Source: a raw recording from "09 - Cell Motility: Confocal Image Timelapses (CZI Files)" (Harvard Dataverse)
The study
Live cells with a constitutive red reporter were imaged hourly in hydrogels (3D culture inferred) under three conditions: Control, Stiff and CondMed (names inferred to mean untreated, gel stiffening and conditioned medium). Each had three gels and three fields per gel, in four sessions on 17-20 May 2023. Species, cell type and gel composition are not stated.

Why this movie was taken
It is one recording of many, made for tracking cell motility, and was not chosen for what it shows. It is CondMed, gel 1, field 3. Left, grey: red reporter, maximum projection of 27 confocal planes (nominal step 5.67 µm). Right: the same signal in red over brightfield (middle plane only), used to track gel drift. Both panels show one 639 µm field, 1.07 µm/pixel; 11 frames, 1 h apart, labelled hours 2-12. What hour 0 marks, and treatment timing and dose, are unknown. Drift in xy and focus is uncorrected, so shared motion is gel or stage drift, and cells may brighten or fade by entering or leaving the imaged depth. Projection hides depth; the brightest parts saturate. Brightfield also shows objects outside the imaged depth, so lack of red does not mean lack of reporter. Large round outlines are unidentified.

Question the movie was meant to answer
Do individual cells move or change shape over these hours, beyond any motion shared by the whole field?

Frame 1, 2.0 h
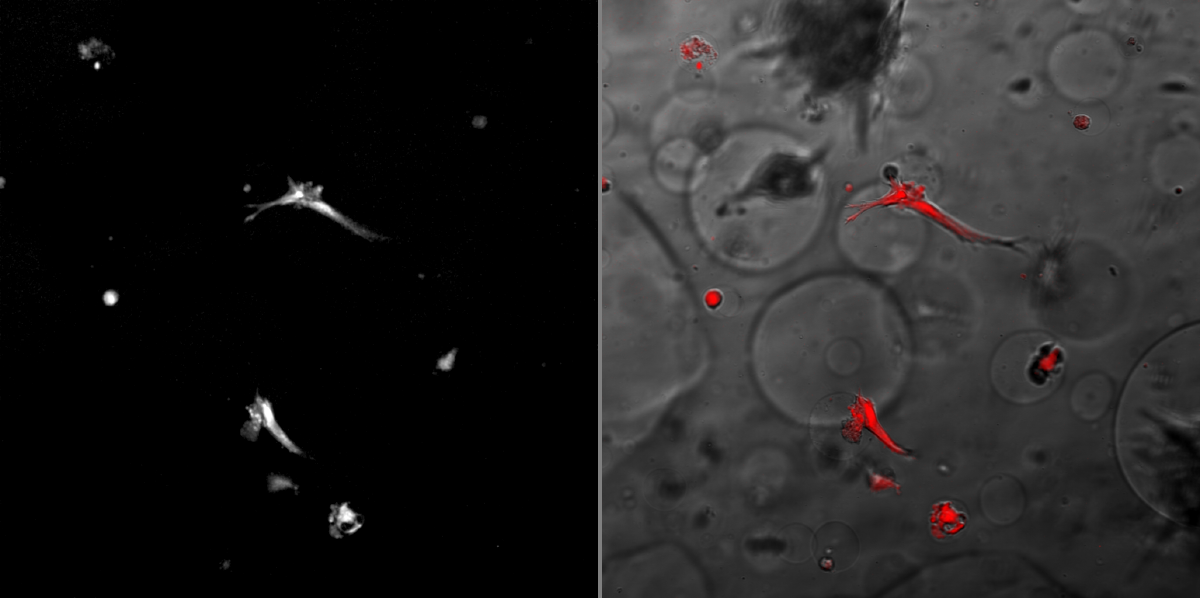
Single cells carrying a constitutive reporter sit scattered through a hydrogel, probably in 3D, and most stand apart. The reporter fills the cell body and processes, so it shows cell shape but not signalling or the cytoskeleton. In degradable synthetic gels, dermal fibroblasts move by elongating, attaching, shifting the cell body and releasing the rear (PMC3857815), and mesenchymal cells often have to clear a path with membrane-bound proteases (PMC6158345). Conditioned medium could supply secreted factors that alter this, but one field without its control cannot show that. The test here is whether individual cells move or reshape independently of the gel.

The cells start in very different states. The central cell is strongly polarized: a forked process extends one way and a tapering one the other, spanning about 150 µm in the reporter and farther in brightfield. A shorter spindle cell, some 90 µm long, has a ragged, spiky broad end beside a dimmer granular mass, perhaps a second cell or shed material. These shapes suggest adhesion and traction, though neither direction of travel nor speed can be read yet. A compact round cell shows no processes, and lumpy, vacuolated or granular bodies may be rounded, stressed or dying cells. Brightfield adds cells with little or no reporter: two large, defocused dark masses, one about 150 µm across, send out thick processes and are probably multicellular aggregates, and a faint cell with a tail lies inside one round outline, or pocket.

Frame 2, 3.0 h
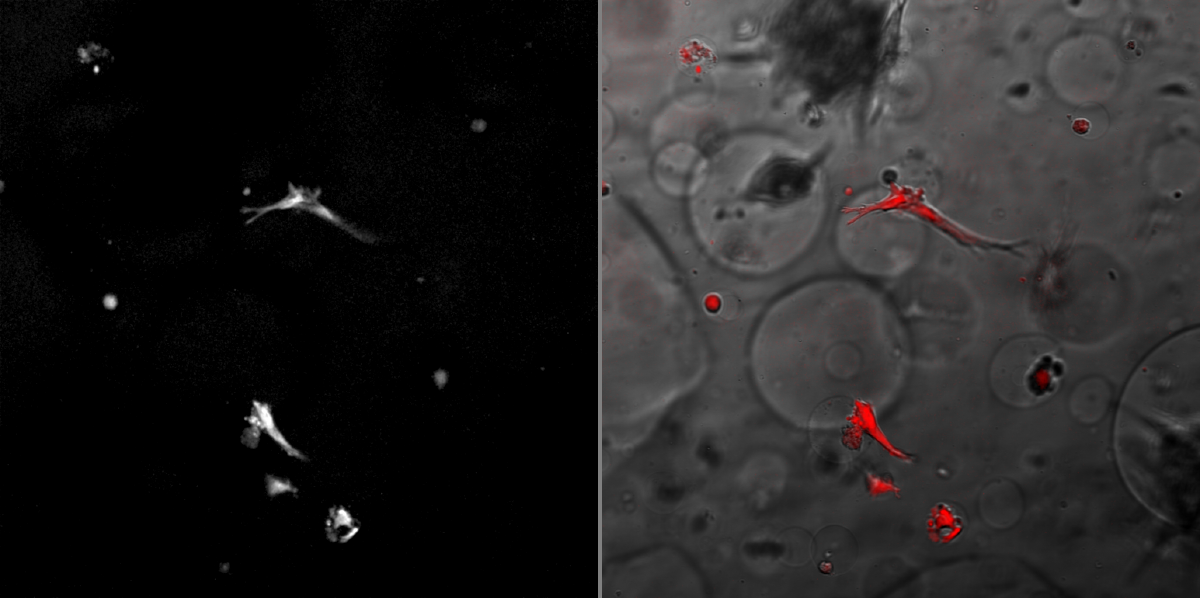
Most cells hold their position, but the vacuolated body right of centre moves and changes shape independently of the gel. The compact round cell, granular body and central cell shift together by roughly 3-6 µm, which is shared drift. The reporter signal of the right-hand body moves about 10-13 µm beyond that, its pointed end is lost, and in brightfield it now lies differently among its dark neighbours. Crawling, contraction and rounding, or passive tumbling could each do this. Its granular, vacuolated look makes stress or rearrangement at least as likely as migration, and one step cannot show persistence.

The central cell keeps its fork, and its long process dims in the reporter while still reaching as far in brightfield, so fading or a slight focus change fits better than retraction. The spindle cell keeps its length and its attached mass, but the fine spike at its broad end is reduced, perhaps a small retraction. Its body has not followed, so any protrusive activity is not yet producing net migration.

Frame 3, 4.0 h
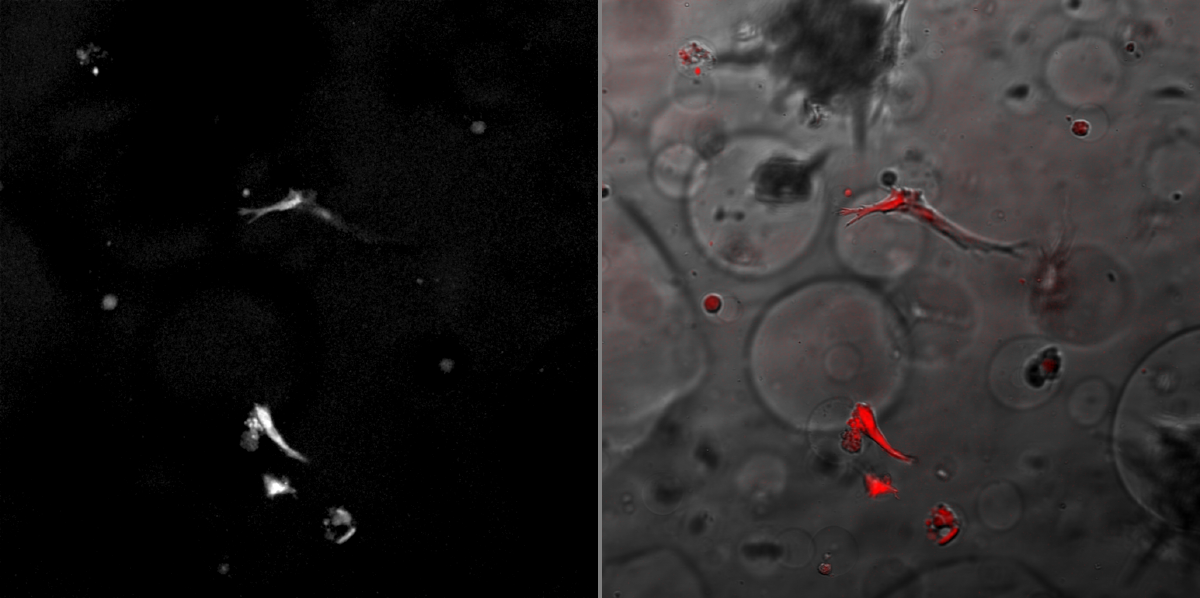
The right-hand vacuolated body is again the only reporter-positive cell clearly moving on its own, but it now goes back. Its signal shifts about 15-18 µm while the compact round cell moves only 1-2 µm, and it returns almost to where it lay at 2 h. The dark neighbours shift back with it by some 10 µm, and the whole group stays inside the same round outline. A swing that reverses within an hour favours rearrangement or rotation within a confined space, perhaps a softer or fluid-filled pocket, over persistent crawling through gel. Active motility remains possible, since no protrusion can be resolved.

The spindle cell keeps its length, bend and attached mass, and the central cell keeps its fork, so both probably remain anchored. The small angular cell brightens and sharpens in brightfield while the vacuolated body below it and the central cell's long process dim, with little change in outline. Opposite changes in a constitutive reporter suggest a depth shift rather than altered expression.

In brightfield, the dark cell left of the central one looks blunter and blockier, which could be partial retraction or focus.

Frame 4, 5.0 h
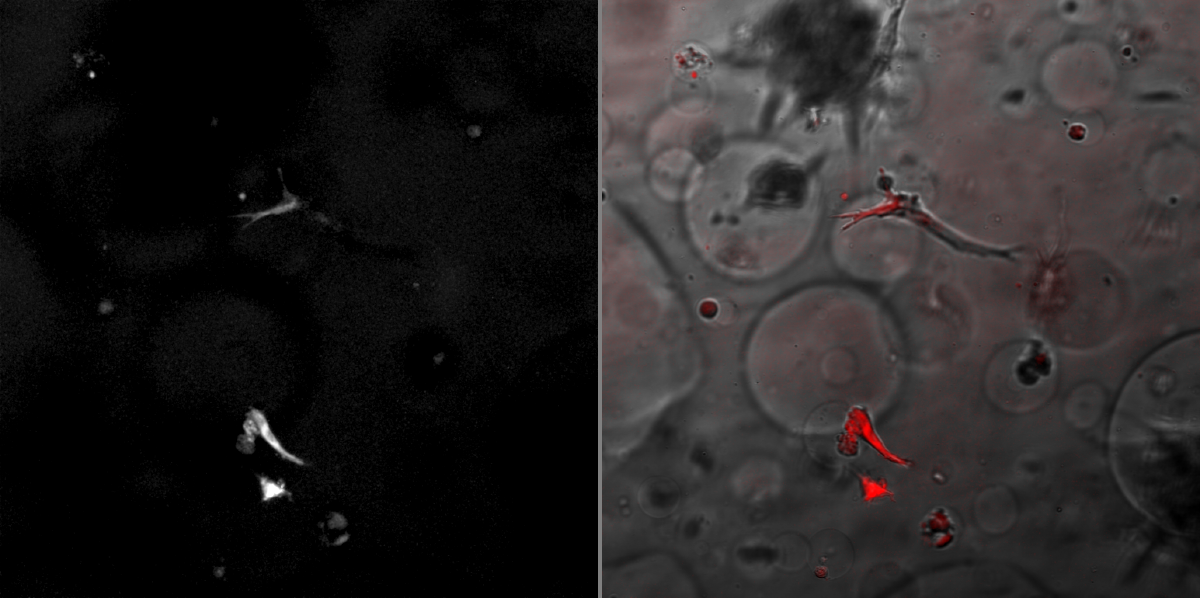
The cell inside the pocket below the central cell is now clearly active. Seen only in brightfield, it moves about 25 µm beyond the 5-6 µm shared drift, toward the top of its pocket, and its straight tail bends into a curve. A shape change together with a displacement this large fits crawling or pulling on the pocket wall, although turning in a loose space is possible. A blurred second process also appears on the large upper aggregate, pointing toward the dark cell below it, through outgrowth or a shift in focus.

The central cell's body stays put. Its fork is sharper in brightfield, and one tip reaches roughly 8 µm farther than drift explains. Its long process is nearly gone from the reporter and has softened in brightfield, so this tilted cell is probably being sampled farther along its length. The thin process at the fork's base matches a neck to the small round body seen since 2 h, so it need not be new. A small bead now sits on that round body.

The angular cell's spike was already present, out of focus. The right-hand body's signal shifts another 12 µm or so, shrinks and dims inside its pocket.

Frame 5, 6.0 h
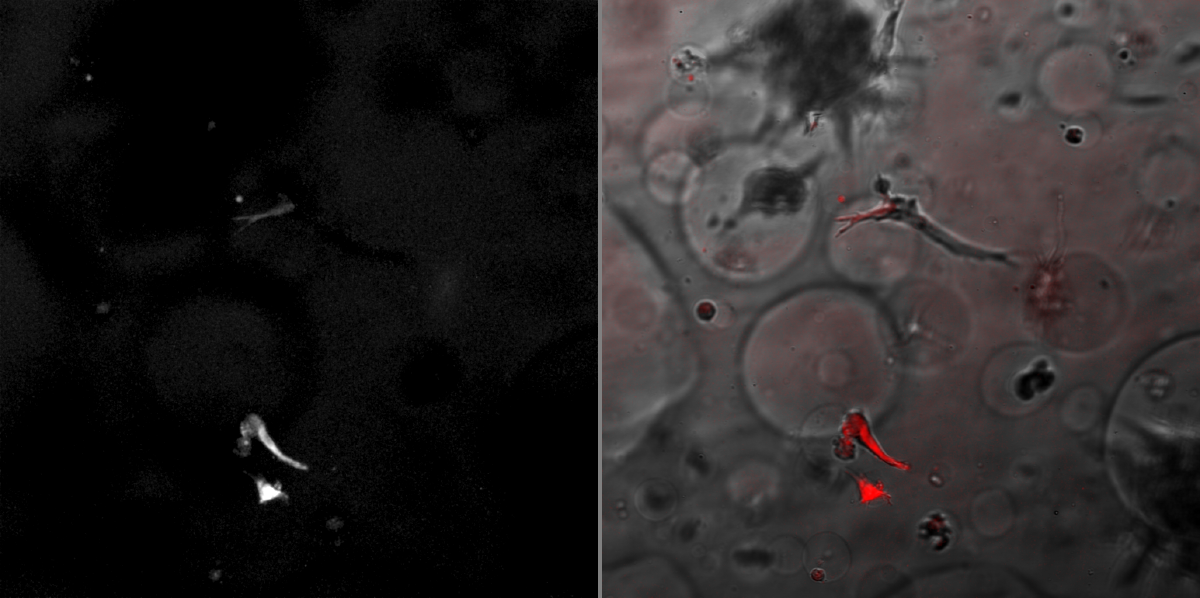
No reporter-positive cell clearly migrates this hour, but cells seen in brightfield do move. The pocket cell travels back about 30 µm beyond the 3-5 µm shared drift and now has a star shape with several short arms and a tail. Such rapid reversal and re-spreading suggests active probing of the pocket wall, although tumbling is not excluded. A defocused dark spindle near the upper right of the field stretches from under 50 to about 70 µm and shifts some 15-20 µm, which looks like elongation along a path through the gel.

The central cell keeps its two-pronged fork and long process. The neck at the fork's base fades from the reporter, yet the round body and stub there persist in brightfield, so nothing has visibly retracted. The round body now has a small point.

The compact round cell, the small upper-right cell and both vacuolated bodies dim as they soften in brightfield, while the spiky cell at right gains a faint reporter haze and its long process sharpens. A depth shift probably explains both. The right-hand dark cluster compacts and shifts roughly 10-13 µm beyond drift inside its outline, again suggesting confined rearrangement. The spindle cell stays in place.

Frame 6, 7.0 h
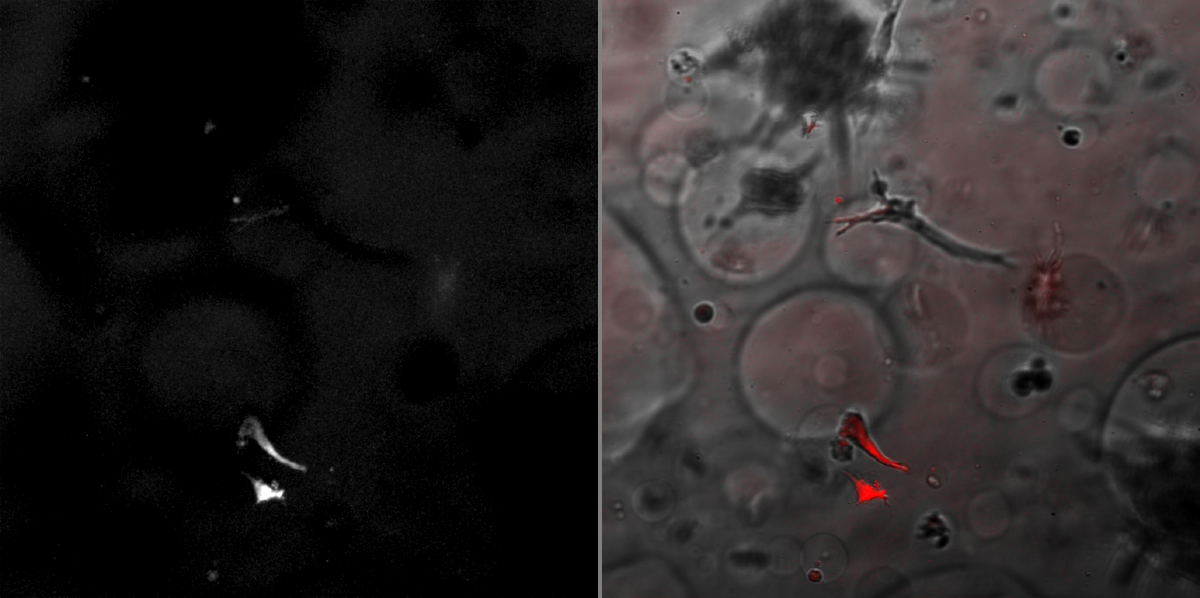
No reporter-positive cell migrates this hour, but the pocket cell moves again. Its star shape is replaced by a narrow, curved body about 35 µm away beyond drift, against the top of its pocket. It is blurred there, so it has probably also changed depth, but focus alone would not carry it to a new place. The dark upper-right spindle is gone from its track; a dim body at a pocket edge some 35-40 µm on is probably the same cell. A second dark cell enters nearby and advances about 30 µm.

The spindle and angular cells move only with the roughly 3-4 µm drift, but the angular cell's side arm thickens into a blunt lobe, perhaps a local protrusion. The spiky cell gains reporter while the central cell's fork and the compact round cell dim, which fits depth better than altered expression. The spiky cell's long thread shows no outgrowth and in brightfield ends nearer the body.

The granular mass beside the spindle cell loses much of its reporter and its fine granularity, so altered depth is likely, though leakage from a dying cell is possible. The spindle cell probably remains anchored. The right-hand dark cluster becomes a three-lobed clump inside its outline, further supporting confined rotation or rearrangement.

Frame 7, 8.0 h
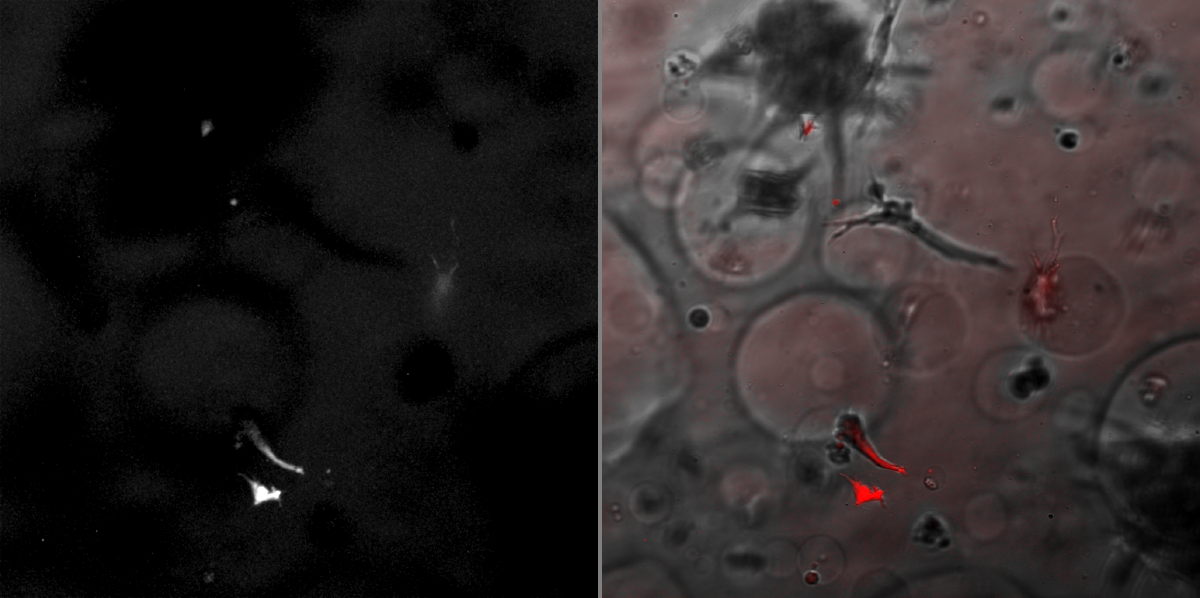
No reporter-positive cell clearly migrates this hour, but the large upper aggregate appears to extend. Its thick process toward the central cell's fork, little changed until 6 h, now ends about 20 µm farther out than at 7 h. Collective outgrowth or a cell leaving along that track would look like this; because the process is defocused, a tilted process entering focus remains possible. The pocket cell lengthens into a spindle along its pocket wall, moving some 12 µm.

The spiky cell resolves into two prongs about 15-20 µm long and a separate distal thread some 55-60 µm from its body. Faint traces of the prongs, and the thread in brightfield, were already present, so the cell is probably coming into the imaged depth rather than sprouting. The central cell fits this: its fork disappears from the reporter but persists in brightfield, so it has not visibly retracted.

The angular cell's small ring-like bulge becomes a more solid lobe, perhaps bleb or ruffle remodelling, although depth or saturation could produce this. The spindle cell's broad end dims while its narrow tip brightens, but its outline moves only with the roughly 3-4 µm drift. The right-hand dark cluster keeps its lobes, less sharply, and tilts back within its outline.

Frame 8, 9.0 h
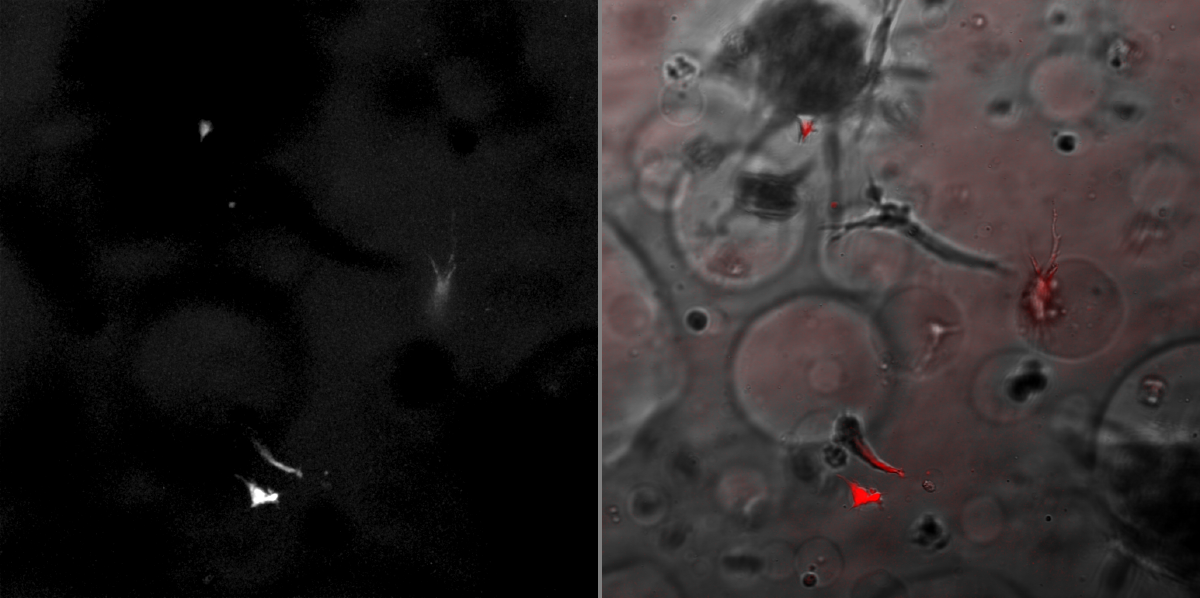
The pocket cell makes another large move while the reporter-positive cell bodies stay in place. It crosses about 35 µm to the far side of its pocket, beyond the 3-4 µm shared drift, and becomes star-shaped again, with a short arm on the wall and a long tail trailing back. It probably alternates between compact, spindle and star forms as it gains and loses contacts with the wall. The upper aggregate's process advances roughly another 20 µm and now meets the level of the central cell's fork, still out of focus.

The spiky cell keeps its two prongs and brightens. Its long thread links more clearly to the body and in brightfield ends about 15 µm farther out, so it may be extending, although a small depth change could add length.

The spindle cell's broad end loses more reporter, leaving mainly the narrow half labelled, yet brightfield still shows the whole bent body, softer at the broad end and sharp at the tip. A tilted cell leaving the imaged depth fits best; its rear has not visibly pulled in. The angular cell keeps its spike and side lobe, so it is not clearly retracting. The right-hand cluster changes little within its outline.

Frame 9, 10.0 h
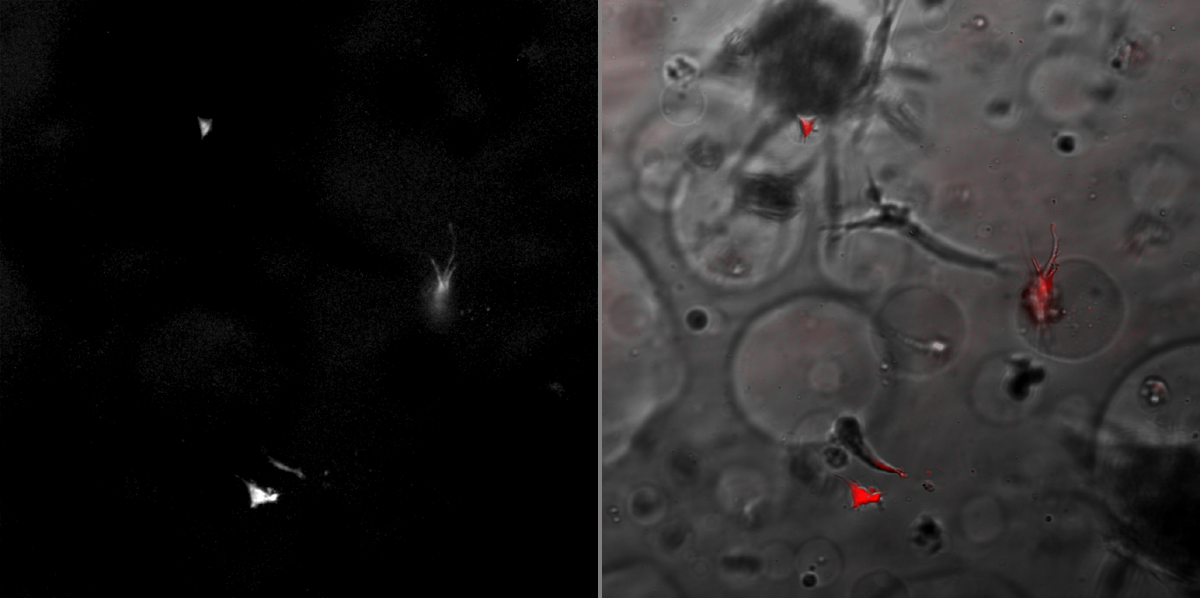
The upper aggregate's process makes its largest advance so far, roughly 30 µm, and now passes the level of the central cell's fork. Its darkest stretch has moved outward too, as it would if cell bodies were moving along the track, though tilt out of focus could mimic part of this. The fork itself stays in place in brightfield, so the two show no visible pull on each other.

The star-shaped pocket cell moves about 17 µm within its outline, and its downward tail is replaced by one pointing sideways, while the angular and compact round cells shift by no more than about 1-2 µm. This continues its hourly changes of polarity, although turning in a loose pocket cannot be excluded. The dark cell at the upper-right pocket edge shifts some 25 µm.

The spiky cell keeps its body and two prongs in place, but its long thread now ends roughly 15 µm nearer the body, curved and with a distinct tip. The thread is brighter, so simple fading fits poorly. Myosin-driven retraction is plausible, although a tilt in depth could also shorten it.

The spindle cell loses more reporter from its broad half, yet its bent body stays put. The right-hand dark cluster rearranges again inside its outline.

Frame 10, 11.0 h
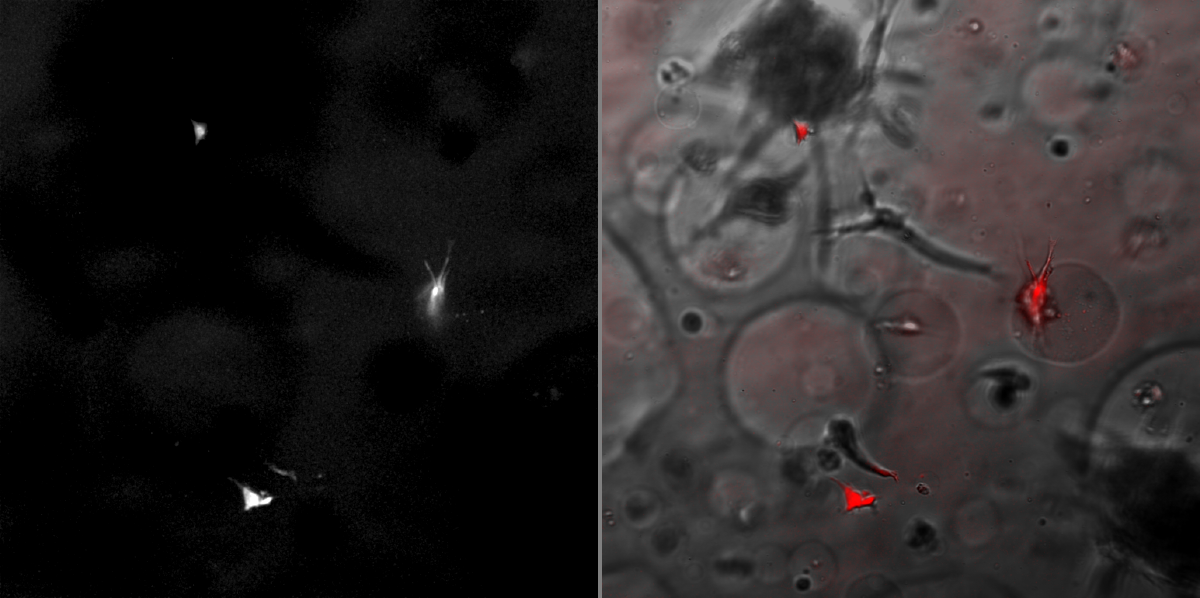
The small star-shaped cell again moves more clearly on its own than any other single cell. Its body travels about 30-35 µm beyond the 6-8 µm shared drift, toward the pocket edge where its sideways tail ends. The tail's far end barely shifts relative to that edge, while the visible tail shortens from nearly 60 to about 40 µm. A cell anchored at the wall and hauling itself in by actomyosin contraction would look like this. Tumbling or a depth change cannot be excluded.

The right-hand cluster also changes form: one dark part spreads into a flat arm about 50 µm long beside the rest, and the group shifts some 11 µm. Spreading of one cell along the pocket wall would do this, so the cluster may not be only passively turning.

The spiky cell's long thread ends another 15 µm or so nearer its body, though its reporter brightens and its prongs sharpen. Continued retraction is plausible, but so is tilt. The upper aggregate's process gains only about 10 µm. The dark cell left of the central one regains tapered ends, through elongation or focus. The central and spindle cells stay put.

